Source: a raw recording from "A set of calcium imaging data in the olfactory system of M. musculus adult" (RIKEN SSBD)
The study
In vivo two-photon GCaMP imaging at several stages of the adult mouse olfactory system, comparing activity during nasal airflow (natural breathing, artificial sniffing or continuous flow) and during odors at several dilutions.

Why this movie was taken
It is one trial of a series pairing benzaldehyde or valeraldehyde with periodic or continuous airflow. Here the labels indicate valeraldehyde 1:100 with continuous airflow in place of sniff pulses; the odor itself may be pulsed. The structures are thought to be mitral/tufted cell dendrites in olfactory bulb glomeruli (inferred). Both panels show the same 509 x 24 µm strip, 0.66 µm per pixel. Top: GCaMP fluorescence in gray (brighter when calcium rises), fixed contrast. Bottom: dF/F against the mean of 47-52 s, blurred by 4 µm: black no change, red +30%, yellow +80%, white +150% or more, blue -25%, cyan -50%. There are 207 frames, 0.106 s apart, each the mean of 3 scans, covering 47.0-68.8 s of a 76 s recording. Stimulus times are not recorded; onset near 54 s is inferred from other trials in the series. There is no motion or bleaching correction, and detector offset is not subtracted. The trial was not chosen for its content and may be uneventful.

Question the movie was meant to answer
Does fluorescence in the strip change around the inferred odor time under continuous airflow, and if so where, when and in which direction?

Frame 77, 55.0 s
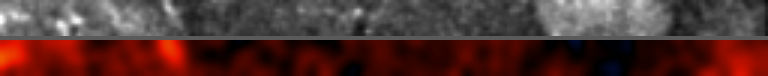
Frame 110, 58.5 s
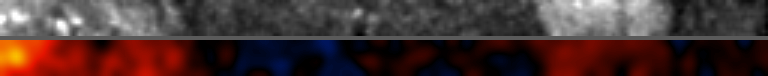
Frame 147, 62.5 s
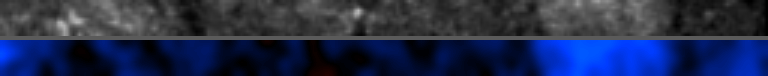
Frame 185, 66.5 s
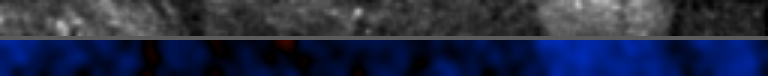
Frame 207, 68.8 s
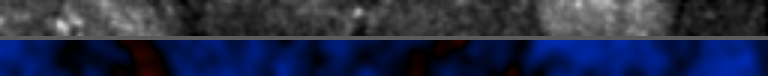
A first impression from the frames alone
Deep, glomerulus-bounded calcium dip right after the last burst, with two-phase partial recovery. Seen: after the last burst near 60.1 s the bright glomerulus drops in under a second to about -29%, fills its whole outline up to a sharp border, recovers quickly at first and then stalls near -13%. The central glomerulus next to it stays within a few percent of baseline. Inference: tonic calcium entry was present before the odor and was removed or inhibited, one glomerulus at a time. The fast and stalled phases probably have different causes: lifting of inhibition or adaptation, then drift or lost tonic drive. Because the detector offset is not subtracted, the true fractional fall is probably larger. Bleaching cannot explain so abrupt and partly reversible a fall.

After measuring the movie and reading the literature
Valeraldehyde leaves one glomerulus below its resting calcium
When pulses of one smell (valeraldehyde) end, calcium in an olfactory glomerulus that the smell had been exciting drops abruptly below its starting level for many seconds, in 3 of 3 valeraldehyde trials and 0 of 3 benzaldehyde trials in this single imaged strip, and in the one valeraldehyde trial with pulsed air the glomerulus also largely stops following the air pulses for a while.

First, what could not be tested: there are no odorless trials, stimulus traces, reference channel, drugs or sensory-axon recordings, and every movie opened shows the same strip. The cause is therefore inference.

The dip is real. Under continuous airflow, valeraldehyde evokes ten bursts about 0.6 s apart in the bright glomerulus. After the last (+0.19 at 60.12 s) calcium crosses its pre-odor level at 60.44 s and reaches -29% at 61.07 s. It fills the glomerulus to its border. Movement is below 0.1 pixel, and averaging or blurring cannot make a seconds-long fall. The left and far-right domains dip less; the two central ones stay within 3% at first.

In this glomerulus the abrupt dip occurs in 3 of 3 valeraldehyde and 0 of 3 benzaldehyde trials. It shrinks to -8% in trial 132 if pre-odor drift is extrapolated, but stays at -26% and -15% in 133 and 135. Benzaldehyde trial 128 excites the glomerulus far more strongly without a dip, and drive does not predict dip across 30 domain-trials, so simple rebound is unlikely.

Airflow locking can be measured only in the two periodic trials. After valeraldehyde (135) the glomerulus keeps 22% of its locking, recovering to 67%; after benzaldehyde (131) it keeps 137%. Across 10 domain-trials, lost locking goes with deeper dips (rho 0.70). The evidence is not all one way: the left domain loses half its locking after benzaldehyde too, dim-left dips after benzaldehyde with locking intact, and in 135 locking falls in 4 of 5 domains, which a temporary airflow change could also cause. Against that, dim-left is already suppressed during valeraldehyde.

A baseline sinking gradually during the odor fits better than a fall at its end in 3 of 3 valeraldehyde trials, weakly in 132. Synthetic tests recover the right model in 16 of 16 runs, and benzaldehyde 128 shows no sinking. So the loss probably begins during odor and is uncovered when the bursts stop.

The first reader's core inference, removal or inhibition of tonic activity, is the best explanation (about 65%). Two parts fail: two-phase recovery appears in 1 of 3 trials, and the loss is not confined to one glomerulus. Sensory-neuron and bulbar sites cannot be separated.

The nearest opened paper, PMC3578271, reports inhibited glomerular regions and neurons during odor. Suppression through lost glutamate drive and airflow-sustained basal activity are also known. What remains is an excited glomerulus left depressed after odor. The likely source, Iwata et al. 2017, could not be read and may plot it.

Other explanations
1. Inhibition built up within the bulb (periglomerular, presynaptic GABA-B, granule or short-axon cells): about half of the 65%, as a site. For: seconds-long, spares some neighbours. Not distinguishable here.
2. Inhibition, inverse agonism or adaptation in the sensory neurons: the other half, as a site. For: odor specificity in this glomerulus and parallel loss of airflow locking. No direct evidence.
3. Intrinsic after-hyperpolarization or undershoot after strong firing, about 10%. Against: benzaldehyde 128 excites the glomerulus far more (peak +1.11 vs +0.29) without a dip; drive does not predict dip over 30 domain-trials (rho 0.17, p 0.37).
4. Airflow or valve change at odor end, about 15%. For: no stimulus trace; the left and far-right domains dip in most trials of both odors; in 135 locking falls in 4 of 5 domains (14-45% of pre-odor), as a temporary weakening of airflow after the valeraldehyde line closes could do. Against: dim-right locking is unchanged in 135 (104%, though small and noisy) and its mean is spared; dim-left is already suppressed during odor; 131 keeps locking in E, dim-left and dim-right.
5. Focus shift, blood-volume shadowing, bleaching or drift alone, about 10%. Against: stable registration, sharp borders, abruptness, partial recovery, loss of locking. For: drift clearly contributes in 132 and 129.

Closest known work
Nearest opened: PMC3578271: calcium decreases in spontaneously active juxtaglomerular neurons, and 11% of responding glomerular regions INHIBITED. Same: glomerulus-level fall from a tonic level. Differs: the fall is during odor and often ends rapidly at odor end. Left as new: an excited glomerulus that is uncovered as depressed after odor, with depressed airflow locking in one periodic trial.
PMC8059884 (opened in passages): suppressive mitral/tufted calcium responses nearly always accompany suppressed glutamate input. Differs: scored up to 500 ms after odor.
PMC13116878 (opened in passages): glomerulus-specific basal calcium, partly sustained by airflow. Differs: awake, no post-odor dip.
PMC4585128 (opened in passages): responses reduced for minutes after a 30-s odor. Differs: tested by later odor pulses.
PMC7335155 (opened in passages): antagonism and inhibitory responses in sensory neurons. Differs: odor mixtures.
PMC11908152 (opened in passages): concentration-dependent excitation and suppression of glomeruli.
PMC7378796 (opened in passages): respiration-locking; cites Iwata 2017.
PMC3610170 and PMC8127944 (opened in passages): nothing on a post-odor dip in the passages returned.
Not opened: Iwata 2017 and Inagaki 2020 (Widespread Inhibition, Antagonism, and Synergy in Mouse Olfactory Sensory Neurons In Vivo), known from reference lists only.

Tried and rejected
Two-phase recovery as a general feature: rejected. 132 barely recovers (one exponential, tau ~28 s, or a straight line fit as well) and 135 fits one exponential of ~6.8 s (smoothed trace, so its BIC is optimistic). Dip scaled to own excitation: no relation. Airflow-locking loss as specific to valeraldehyde across domains: rejected, since the left domain loses it after benzaldehyde too. Gray-panel percentages taken literally (-0.49) rejected: the display floor inflates them. The automatic time-of-dip in a check started its search at 61.29 s, so its 61.29 s values are a script error and unused. Absolute baselines were not compared across movies because the contrast floor differs. Linear drift extrapolation probably over-corrects 132: by arithmetic it predicts about -0.25 near 68 s, below the observed -0.19.

